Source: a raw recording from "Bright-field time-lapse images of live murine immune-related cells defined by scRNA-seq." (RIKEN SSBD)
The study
The depositors filmed single live mouse cells in bright field, isolated them with an automated cell picker and profiled them by single-cell RNA sequencing, which gave each cell its type. One set covers three cell lines (T cell, leukemia, hematopoietic progenitor); the other covers primary CD4+ T, CD8+ T and B cells from blood.

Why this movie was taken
It is one of many single-cell recordings pairing live images with a sequencing-based cell type, and was not chosen for any event. This cell was typed as the leukemia line; the lines were apparently imaged as a mixture (inferred from the file name). Greyscale transmitted light, Nikon Ti2-E, 20x objective, one focal plane, no fluorescent marker; brightness is optical contrast and depends on focus. There are 30 frames, 1 min apart, 0 to 29 min. The field is 32 x 32 µm, enlarged 4x to 0.08 µm per pixel, with fixed contrast and no averaging. The crop appears re-centred on the cell in each frame, so travel across the dish cannot be read. Any other cell in view is of unknown type. No treatment or control is recorded; medium, temperature and substrate are unknown.

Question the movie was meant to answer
What do the shape, outline and internal texture of this cell look like over 29 min, and do they change?

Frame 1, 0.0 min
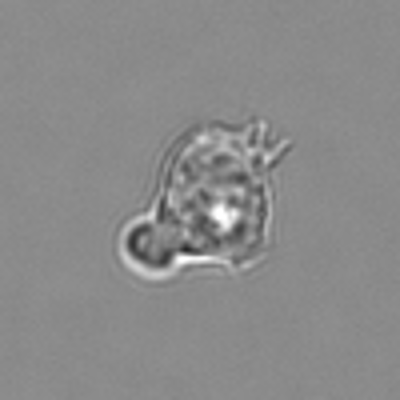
This is a single mouse leukemia-line cell, a blood-lineage cell whose shape is set by an actin-myosin cortex beneath the plasma membrane. In such cells generally, actin polymerization pushes out sheets and spikes, while myosin contraction raises internal pressure, retracts the rear and can drive out rounded blebs. The recording asks whether outline and internal texture change over 29 min without any recorded treatment; the cell's identity comes from its RNA profile, not from these images.

The cell is already polarized rather than resting as a sphere. Its body, roughly 8 by 12 µm, carries a smooth knob about 4–5 µm across at one corner, and thin spikes 2–3 µm long at the opposite one. The knob looks largely free of granules, which suits a bleb better than a uropod, where T cells and leukemic B cells gather vesicles (PMC9763939); a small attached body is also possible. The spikes could be filopodia or retraction fibres, so one frame cannot say which end leads. The inward-curved margin beside the knob suggests a cortex under tension between anchored points. Organelles probably make the body's coarse texture; the intense central spot may be a vacuole or refractile granule, or light focused by a thick region. The continuous outline gives no clear sign of lysis.

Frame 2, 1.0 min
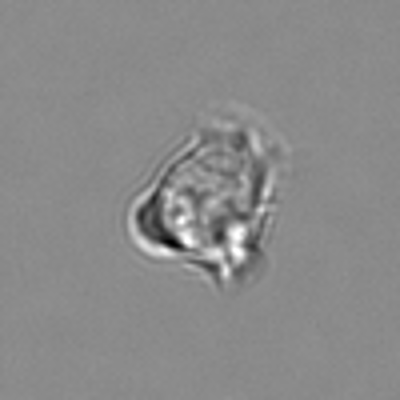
The cell is remodelling its cortex quickly: within a minute its necked knob has become a broad, granule-poor cap continuous with the body. This weakens the idea of a separate attached body. Either cortical actin-myosin is drawing a bleb or other bulge back in, or granular cytoplasm is advancing into it. Granules now lie closer to the cap, but re-centring hides which part moved.

At the opposite end, the distinct spikes are no longer visible, and a faint veil extends about 2 µm beyond the body. This is probably a thin actin-driven lamellipodium or a ruffle rising out of focus, which would favour that end as the front, though one interval cannot establish it. On the side next to the cap, the small corner present at 0 min has grown into a thin, pointed protrusion, so protrusion is not confined to one pole.

The central refractile spot has given way to several near the cap and the point, consistent with organelles being carried along as the cell deforms, though focus could contribute. Such coordinated reshaping suggests a live cell with an active cortex; whether it is moving cannot be read.

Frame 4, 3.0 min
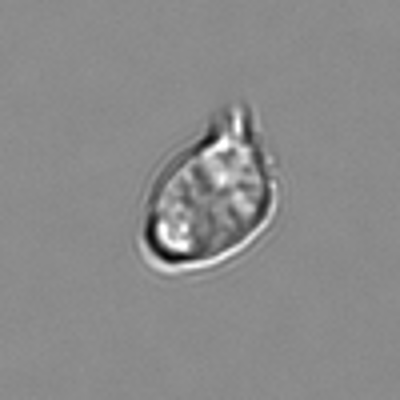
The cell has withdrawn its scattered protrusions and gathered itself into a compact teardrop with one clear axis. Within the first minute it lost both the pointed side protrusion and the wide veil, leaving a rounded outline with a few fine spikes near the former veil. By 3 min a stalk about 3 µm wide and long projects from that end, while the opposite cap has merged into a smooth, blunt pole. Loss of protrusions within a minute suits rapid actin turnover with myosin-driven cortical contraction.

Granular cytoplasm now reaches close to the cap's edge, so the former knob shares the cell's interior. Cytoplasm may have flowed into it, or its cortex may have drawn back.

The stalk weakens my earlier leaning toward the veil end as the front: it could be a contracted tail still holding the substrate, or a new protrusion tilting out of focus. Without visible travel, direction stays open.

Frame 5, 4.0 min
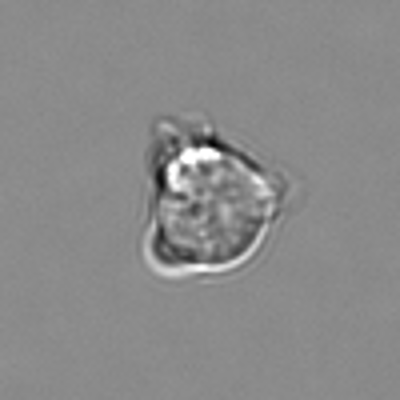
The cell has exchanged its teardrop outline for a three-cornered body about 10 µm across, rebuilding one end while its smooth pole stays in place. The stalk has gone. Irregular folds and short points 2–3 µm long now occupy a broader stretch of margin, shifted to one side of where it stood, and a small thin tip has appeared on the flank.

Replacement within a minute suits ruffles built by rapid actin assembly and makes a long-lived anchored tail less likely, although a released tail could also recoil this fast.

The blunt pole persists and now carries a smooth, shallow lobe set off by slight indentations. It may be a new bleb or the earlier cap bulging again, driven by cortical contraction elsewhere. The strong refractile patch at this pole has gone, while the one that lay beneath the stalk has grown and now spans the base of the folds; the cell probably tilted or thickened there, so organelle transport need not be involved. Rotation could explain part of the rearrangement, and direction remains unreadable.

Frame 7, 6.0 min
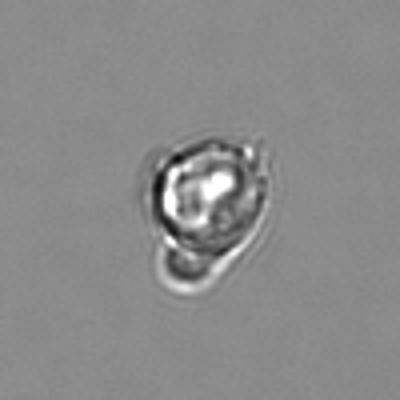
The cell has contracted its main body into a near-sphere about 9 µm across, leaving its smooth-pole lobe standing out as a distinct knob. At 5 min it was stretched to about 12 µm, the lobe broad, tapered and open to the body's cytoplasm. A minute later body and knob together are still about 12 µm long, but the lobe has narrowed to a smooth, granule-poor bulge about 4 µm wide, pinched on one side and bordered by a taut, straight margin on the other. The footprint fell by about a tenth, so the body probably drew in around the lobe rather than inflating it, although some cytoplasm may have been squeezed across. The lobe has lasted since at least 4 min, longer than the 10–30 s of bleb expansion in other cells but compatible with a 1–2 min retraction (PMC4632591); a longer-lived rear bulge is also plausible, and blebs could recur between frames.

Opposite the knob, the folds resolved into separate spikes up to about 2.5 µm long at 5 min, then mostly withdrew, leaving a small tuft. The smooth pole has thus persisted since 3 min. The body's stronger interior contrast suits a thicker, rounder cell, but a focus shift could add to it.

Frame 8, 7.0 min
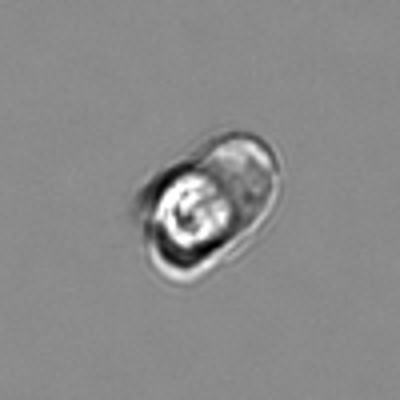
The cell has bulged at its other end within a minute. The small knob has broadened into a shallow, smooth cap about 2 µm deep, while the opposite, formerly spiky end now carries a broad, smooth lobe about 6–7 µm wide. The near-sphere has become a capsule roughly 13 µm long, notched on one flank and taut along the other.

The footprint has not grown, so the cell has mainly redistributed its contents rather than spread. Cortical contraction around the old knob end probably drove cytoplasm into a weaker or newly protruding region opposite. The rounded, spike-free margin favours pressure-driven expansion, but actin assembly could also build this lobe in a minute. Its weak contrast suggests thinner or granule-poor cytoplasm. The strongly refractile compartment near the old knob is probably a thick region, perhaps holding the nucleus and crowded organelles; tilt or focus may exaggerate the difference.

Smoothness therefore no longer distinguishes the two poles, although tumbling could contribute. The one-sided notch and unequal halves give no good evidence of division.

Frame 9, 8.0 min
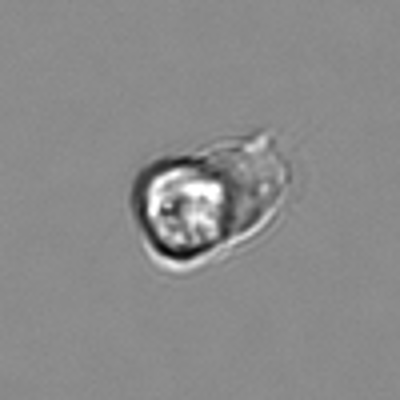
The cell has kept its two-part form but converted the lobe from a smooth swelling into an irregular, probably thinner protrusion. The lobe still extends about 5 µm beyond the body. Its survival into a second frame does not exclude a bleb, since blebs in other cells expand in 10–30 s but take 1–2 min to retract (PMC4632591). Its changed margin says more: the rounded cap has become a fainter, angular edge with a short ruffle or spike, under 2 µm long, at one corner. Actin has probably assembled beneath its membrane, turning the lobe into a lamella-like protrusion; this weakens my 7-min preference for purely pressure-driven expansion, although a bleb that later recruited actin would also fit.

Small refractile granules now stand out in the lobe, either carried in with cytoplasm or revealed by thinning or a focus change. The thick, strongly refractile body has rounded up and lost the faint fringe at its far side, consistent with cortical contraction there. This front-and-body arrangement suits a migrating cell, but travel is unreadable and one minute does not establish stable polarity.

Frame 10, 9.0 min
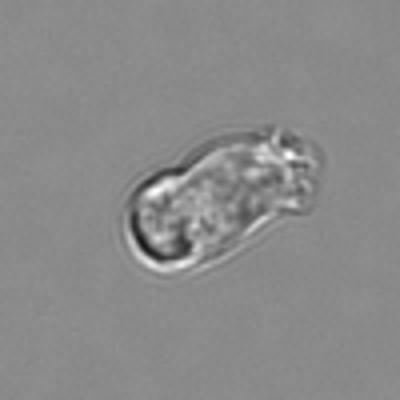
The cell appears to be emptying its thick, rounded body into the protrusion, elongating from about 14 to 16 µm as its footprint grows by about a fifth. The protrusion is now a broad, granule-filled trunk roughly 7 µm wide, while the strongly refractile compartment has mostly faded, leaving a dark-rimmed cap and one bright patch at the opposite end. Cortical contraction around that cap probably drives cytoplasm forward, perhaps with the nucleus, whose outline cannot be resolved. Flattening against the substrate would also enlarge the footprint and lower the body's contrast, and focus may contribute, so flow itself is inferred.

At the far tip, the single corner ruffle has been replaced by a cluster of folds and short spikes spanning the end, with a faint veil beyond. Actin assembly is probably now spread across this pole, strengthening the lamella-like reading from 8 min. The same end has protruded for three frames, favouring it as the front and the smooth cap as the rear, though travel remains hidden. The bright body at 7–8 min now looks more like temporary thickness than a fixed organelle-rich compartment.

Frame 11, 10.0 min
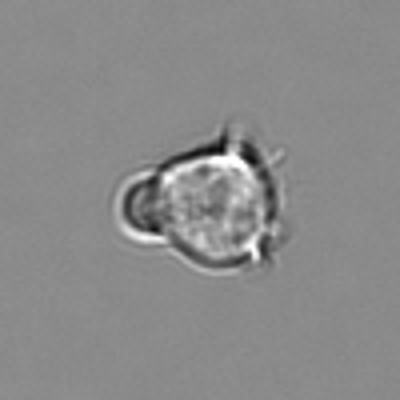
The cell has shortened from about 16 to 12–13 µm, gathering its trunk into a rounded, granular body about 9 µm across. The broad cap at the presumed rear has narrowed to a granule-poor knob 4–5 µm wide. Most cytoplasm has probably passed through the notch between cap and trunk, leaving the knob as a contracting tail remnant, though uropods in other leukocytes usually hold many vesicles (PMC9763939). Fresh blebbing, or cytoplasm returning from the opposite end, could give the same shape.

At that opposite end, the continuous cluster of folds has broken into separate tufts and a fine spike about 2 µm or less from the body, so the sheet of actin protrusion has mostly withdrawn; thicker, rounder margins now support contraction there.

This closely resembles the knob-and-sphere form at 6 min, suggesting a repeating cycle of extending, filling and rounding up. The 6-min knob may likewise have been a tail remnant, but two similar frames do not establish periodicity, and actual advance remains hidden.

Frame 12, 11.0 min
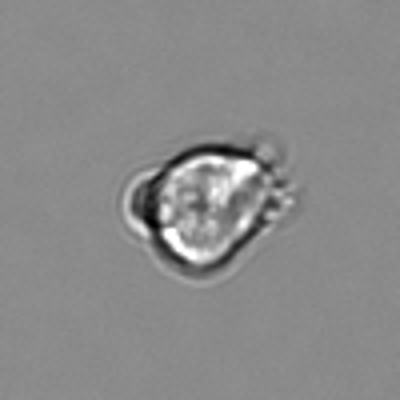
The cell is drawing in its presumed tail while concentrating protrusion at the opposite end. The knob has shortened from about 3.5 to 2 µm in a minute, becoming a shallow, granule-poor cap, while the body has stayed rounded at about 9–10 µm. Actin-myosin contraction probably returned the knob's contents to the body, which supports the tail-remnant reading at 10 min, though a retracting bleb would look similar. A sharp boundary now crosses the knob's base where granular cytoplasm was continuous before; it could be contracted cortex, or just the edge of a thicker body overlapping the cap.

At the other pole, the two separate tufts have given way to one cluster of short folds or spikes, reaching about 2 µm, with a small, faint rounded bulge beside it. Actin assembly has probably refocused there, so the front-rear axis survived rounding up. The straight flank leading to this cluster suggests cortical tension. Retraction fibres remain possible, and travel is still hidden.

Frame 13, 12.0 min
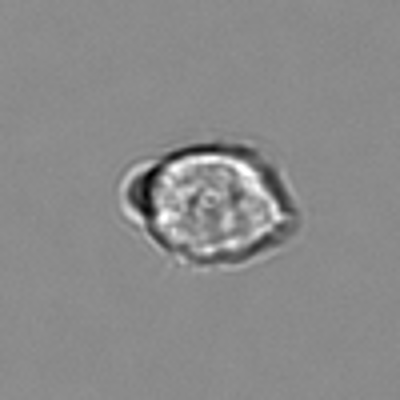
The cell has pulled in its ragged tuft and the small bulge beside it, and it now tapers to a single blunt point, with a faint thin fringe about 1 µm wide at the tip. Two fairly straight flanks meet there, suggesting cortex drawn taut toward one site. Actin may be refocusing into a narrow, thin protrusion, but an adhesion holding the tip while the cortex contracts would look similar, so this end is less clearly the front than I proposed at 11 min.

At the opposite pole, the granule-poor cap still reaches about 2 µm. Its retraction has stalled, which weakens a simple tail-withdrawal reading and suits a more persistent bulge; its lack of visible granules still argues against a vesicle-rich uropod. Tiny projections under 1 µm have appeared on the flank nearer the cap, where the margin was smooth, so small-scale remodelling is not limited to the poles.

The large refractile patches have given way to finer, more even granularity around a small central ring. Because the footprint has not grown, this need not mean flattening; a small tilt or focus change would do it. The ring may be a vesicle or merely diffraction around a granule.

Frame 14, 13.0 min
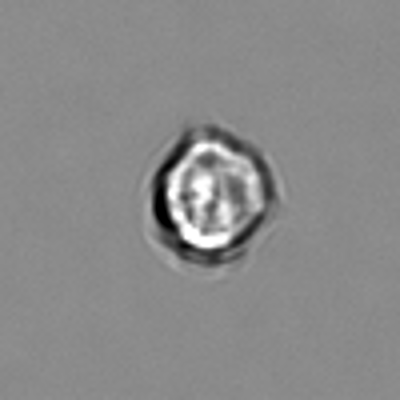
The cell has rounded up along its whole former axis, losing the granule-poor cap and the tapered tip together and shortening from about 14 to 10–11 µm. Cortical actin-myosin contraction probably drew both ends in, and the stronger refraction around the rim and in two or three interior patches suits a thicker body, though focus may add to it. The cap's disappearance weakens my 12-min reading of it as persistent; its retraction may only have paused.

The cortex is not uniformly round: straight facets meet at blunt corners, and a low, poorly refractile apex now sits on one former flank. Along the opposite flank, where tiny projections appeared at 12 min, there is a layered crescent about 1–1.5 µm deep, perhaps a thin ruffle or a shallow bleb. The cell may be starting a new axis roughly perpendicular to the old one, but rolling could have turned the cap beneath the body or into this crescent. The small central ring is no longer recognisable, so a stable vesicle is not supported.

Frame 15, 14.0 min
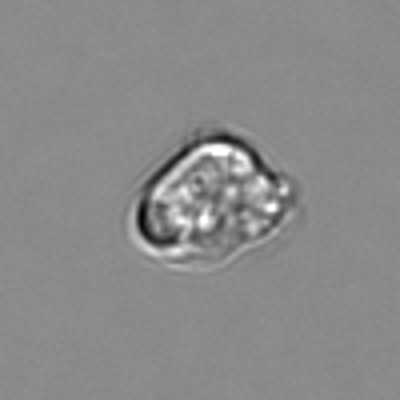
The cell has come out of its contracted state within a minute, spreading into a lopsided, flatter form about 13 µm long. Its long axis runs across the line between the 13-min apex and crescent, so the perpendicular elongation I suggested did not follow. Cortical tension has probably relaxed locally, letting cytoplasm spread: the thick refractile rim survives only along the apex side and around one blunt end, while many small granules can now be distinguished inside. Focus could add to that clarity, but the wider footprint supports real flattening.

On the crescent side, the margin has become a broad, smooth, weakly refractile lobe, probably thin cytoplasm spreading by actin assembly, although a shallow bleb would look similar. This favours the crescent as an early protrusion. A tapered, granule-filled lobe has also grown at one end, with a tiny bump at its tip, so cytoplasm is entering at least two regions. The apex has become a taut arc with faint fringes, giving no sign of a growing front there. Tumbling remains possible.

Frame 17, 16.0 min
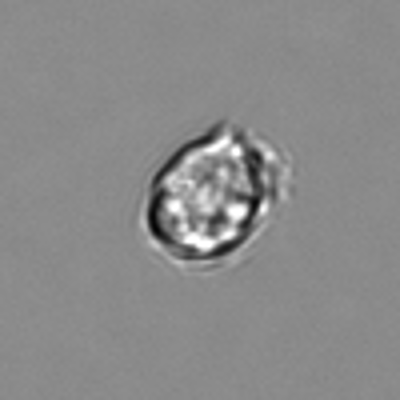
The cell has spread a thin front and then contracted its body behind it. By 15 min the tapered lobe had merged into a broad, finely granular, weakly refractile region, while the thick refractile rim persisted mainly at the opposite end and along one flank. A faint veil reached about 3 µm beyond the broad side, probably a lamellipodium or raised ruffle built by rapid actin assembly.

By 16 min the body is a compact oval, roughly 9 by 11 µm, with a strong rim almost all round and coarse refractile patches. Cortical actin-myosin contraction has probably thickened it, although focus may add contrast. The veil has given way to shorter folds reaching about 2 µm on the same side, so protrusion survives the contraction, as at 11 min.

The smooth lobe on the crescent side thinned to a fringe and is no longer distinct, so my 14-min reading of it as a growing protrusion now looks weak. A small point has formed beside the folds, where a taut flank ends; it could be a new spike or an adhesion-held tip. Travel remains unreadable.

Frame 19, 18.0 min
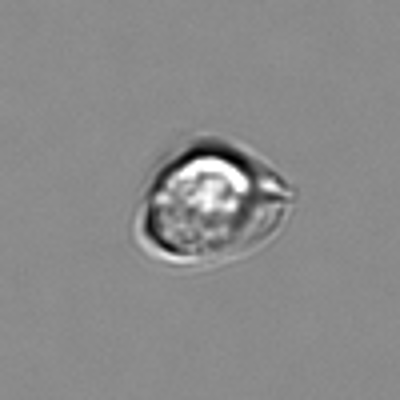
The cell has swapped its ruffled side for a thin, pointed sheet while its thick body rounds up behind it. By 17 min the folds were gone and the small point beside them had blunted, so neither was a lasting structure, and my 16-min view that protrusion survived the contraction holds only for that moment. The same general side had instead become a smooth, weakly refractile margin, probably thin cytoplasm spreading.

By 18 min this side tapers about 3 µm beyond the body to a sharp tip. A refractile rib runs to the tip, with a faintly striated sheet beside it. Rapid actin assembly probably built the sheet, the rib being a fold or an actin bundle; alternatively, an adhesion holds the tip while the cortex contracts away from it, pulling the membrane taut.

The body, now about 8–9 µm across, is sharply set off from the sheet, suggesting that the nucleus and most organelles stay in the thick part. Its strong refractile arc fits local thickening or tilt, so front and rear remain unresolved.

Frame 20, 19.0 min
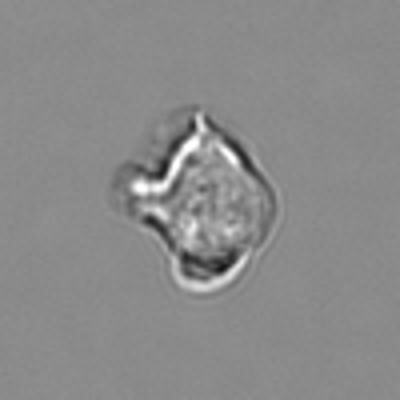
The cell has broken its two-part form and become multipolar within a minute, flattening as it extends at several sites. The strong refractile arc has given way to fine, even granularity across a body about 8 µm wide, which suits relaxed cortical tension and spreading, though focus may contribute.

The pointed sheet is gone, replaced by a smooth flank with a thin granule-poor rim, so neither sheet nor rib lasted there. Roughly opposite, the cell has extended a stalk about 3 µm wide and 3–4 µm long with a faint rounded end. A spike about 1.5–2 µm long marks another corner, and a very faint veil lies between the two, probably a ruffle out of focus. The inward-curved margin joining them suggests membrane held taut between anchored or actin-supported points. Opposite the spike, a smooth cap about 6 µm wide has formed, sharply set off from the granular cytoplasm, perhaps a bleb or uropod-like bulge.

Rotation could have carried the old tip to the spike's position, so no single front can be assigned.

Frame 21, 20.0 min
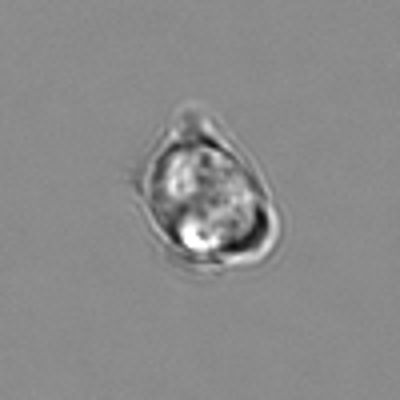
The cell has withdrawn most of its multipolar extensions and gathered into a teardrop, so the branching I described at 19 min lasted about a minute. The 3–4 µm stalk is gone, leaving at most a faint short wisp on a now convex flank. Rapid actin disassembly with cortical contraction, or release of an adhesion, probably let it collapse into the body.

The spike's corner instead carries a blunt, granule-poor tip about 2–3 µm long, with a taut flank leading to it. Thin cytoplasm has probably spread around the spike, though contraction around a held tip would look similar.

The smooth cap has shifted sideways into a crescent beside its former site. Cell rotation could carry it, but the tip kept its place, so one bulge may instead have retracted as another swelled next to it. Stronger rim contrast and coarse refractile patches, the strongest near the old cap site, suggest a rounder, thicker body; focus could exaggerate this. Front and rear remain unresolved.

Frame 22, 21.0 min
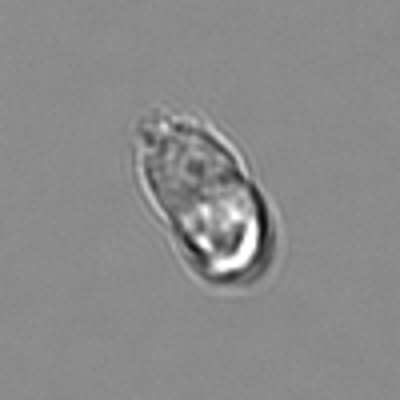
The cell has left its compact teardrop and stretched into a two-part form about 14–15 µm long and 7 µm wide, probably by contracting at one end while cytoplasm spreads into the other. The blunt, granule-poor tip of 20 min has given way to a broad trunk full of fine granules. This supports thin cytoplasm opening a path for later filling, rather than a tip merely held by adhesion. Short folds now cluster at the trunk's far end, mainly at one corner, suggesting renewed actin assembly there.

The opposite end has become a strongly refractile cap that has taken over the crescent's site, so that bulge was short-lived or was absorbed. Shallow indentations on both flanks mark the junction, perhaps a band of contracted cortex; nothing here clearly indicates division.

The arrangement closely resembles 8–9 min, strengthening the idea of recurrent extension and rounding, though not its regularity. The trunk is the likelier front, but tilt could exaggerate the contrast and travel remains hidden.

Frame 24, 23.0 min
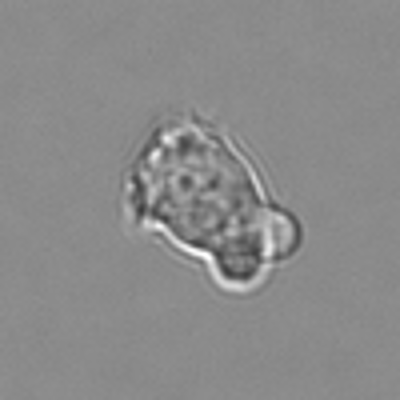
The cell has lost its thick, refractile cap and become a broader, flatter body with a narrow, reshaped rear. By 22 min the cap had given way to a taper with a strongly refractile stalk roughly 3–4 µm long, bent sideways, while folds at the opposite end reached out as a tuft of similar length. Contraction around the old cap probably drove cytoplasm forward, supporting the trunk as front, though neither flow nor travel can be seen directly.

By 23 min the tuft has given way to a ruffled margin spanning most of that end, suggesting that actin assembly has spread sideways. The footprint has grown by about a tenth and the granularity is even, which suits flattening, although focus may contribute.

The rear now carries two lobes: a granule-filled knob about 4 µm wide, probably a uropod-like remnant, and beside it, near the stalk's site, a clear, smooth hemisphere. A sharp line across the hemisphere's base could be cortex left behind as membrane detached, making this the most convincing bleb so far. The two lobes have opposite edge contrast, however, so they probably lie at different heights, and overlap could also draw that line.

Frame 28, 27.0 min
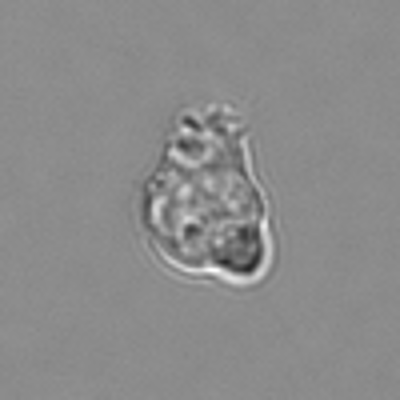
The cell goes through another cycle of contraction and spreading while keeping roughly the same front-rear axis. By 24 min the clear hemisphere is gone. Withdrawal within a minute is quick beside the 1–2 min of bleb retraction in other cells (PMC4632591), so it fits a bleb recaptured by new cortex but does not prove one, and rolling could hide it. The granular knob shrinks too and by 25 min has merged into a compact oval with one strongly refractile arc, probably under cortical contraction. Folds meanwhile gather into a tuft reaching about 3 µm at the opposite end, so actin assembly probably continues there.

At 26 min the body spreads into an angular form with separate points, and a knob returns at the rear. A minute later the points have gone and the cell is a pear about 14 µm long, its narrower end covered in folds. The knob's return suggests a recurrently contracted, uropod-like site, so my 23-min "remnant" reading is too simple. The ruffled end has now lasted since about 21 min, the movie's most sustained polarity so far, though travel remains hidden.

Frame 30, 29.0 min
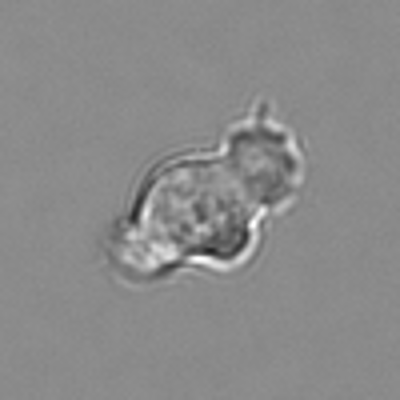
The cell ends the recording by stretching at two ends instead of one, reaching about 18 µm. Its thin tuft and stalk spanned nearly as much at 22 min, but now broad lobes carry the length, and the footprint is its largest. By 28 min the folds at the presumed front had gathered into a narrow tip with a short point. A minute later that end is a rounded lobe about 6 µm wide with a spike about 2 µm long. Cytoplasm has probably pushed into the tip while actin supports the spike, so protrusion continues there although the ruffled margin does not.

The knob shrank to a blunt corner and now bulges from the flank. Opposite the new lobe, where a strongly refractile arc appeared at 28 min, a granular, blurred lobe about 5 µm wide has emerged. It may be a contracted tail or a second protrusion tilted out of focus. This weakens my 27-min reading of the knob as a fixed rear site, though rotation could contribute. The necks alone are no evidence of division.

Across 29 min, outline and texture kept changing within a minute, without clear signs of lysis; actual migration remains unproven.

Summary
This leukemia cell behaves like a pressurised body of cytoplasm inside a restless cortex. Actin assembly probably builds its spikes, folds and sheets, while actin-myosin contraction rounds the body and drives cytoplasm into lobes. These roles come from other leukocytes; no molecule was labelled here.

The cell began polarized, with a smooth knob opposite thin spikes (0 min), and both had changed by 1 min. A smooth pole persisted from 3 to 6 min, when the body rounded up and left it as a knob. The cell bulged at the other end at 7 min and, as its thick body faded, stretched into a trunk at 9 min. It shortened again at 10 min and was compact by 13 min. After spreading and contracting again (14–16 min), it formed a pointed sheet (18 min), then became briefly multipolar (19 min). From 21 to 27 min it kept a ruffled end, mostly opposite a recurring knob, its longest-lasting polarity, before stretching to about 18 µm at two ends (29 min). It showed no clear sign of lysis or division.

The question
Shape and outline clearly change: the cell alternates between compact bodies about 9–11 µm across (6, 13, 16 min; about 12 µm with the knob at 6 min) and elongated forms of 14–18 µm (9, 21, 29 min). Its largest footprint (29 min) exceeds its smallest (17 min) by over two fifths. Its margin switches among smooth lobes, spikes, folds and taut flanks, often within a minute; 0, 7, 12, 19 and 29 min show the range.

The movie answers the texture question only partly. Granularity is fine and even at 9, 23 and 29 min but strongly refractile at 7 and 13 min. Interior contrast falls as the footprint grows (rank correlation about −0.7 over 30 frames), so flattening and rounding probably explain much of it, yet one focal plane cannot separate thickness, tilt and organelle movement. Other leukemia-line recordings differ: two cells also extend and round up repeatedly, while a third stays broadly rounded after meeting a neighbour. A progenitor-line cell from the same plate was irregular at first, then nearly round. These few cells cannot show what is typical of the line, and re-centring hides migration.

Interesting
1. The cell repeatedly extends and rounds up (7–10 and 21–25 min). This could be a crawling cycle driven by alternating protrusion and contraction. Confidence is moderate for recurrence, low for regularity or locomotion. Uncropped tracking, faster imaging and actin and myosin reporters, with ROCK or Arp2/3 inhibition, would test it.

2. Smooth knobs recur (0, 6, 10, 23, 26 min), and a clear hemisphere with a sharp basal line appears at 23 min and is gone by 24 min. The early knobs hold few visible granules, unlike vesicle-rich uropods (PMC9763939); the granular knob at 23 min suits one better. The hemisphere may be a bleb, although in other cells retraction takes 1–2 min (PMC4632591). Confidence is low, since rolling could mimic both. Membrane and cortical-actin labels in fast three-dimensional imaging would distinguish them.

3. The refractile compartment at 7–8 min largely fades by 9 min as the trunk fills with granules and the footprint grows by about a fifth. The nucleus may pass forward with the cytoplasm, or the body may simply thin. Confidence is low; a live nuclear dye with focal stacks would decide.

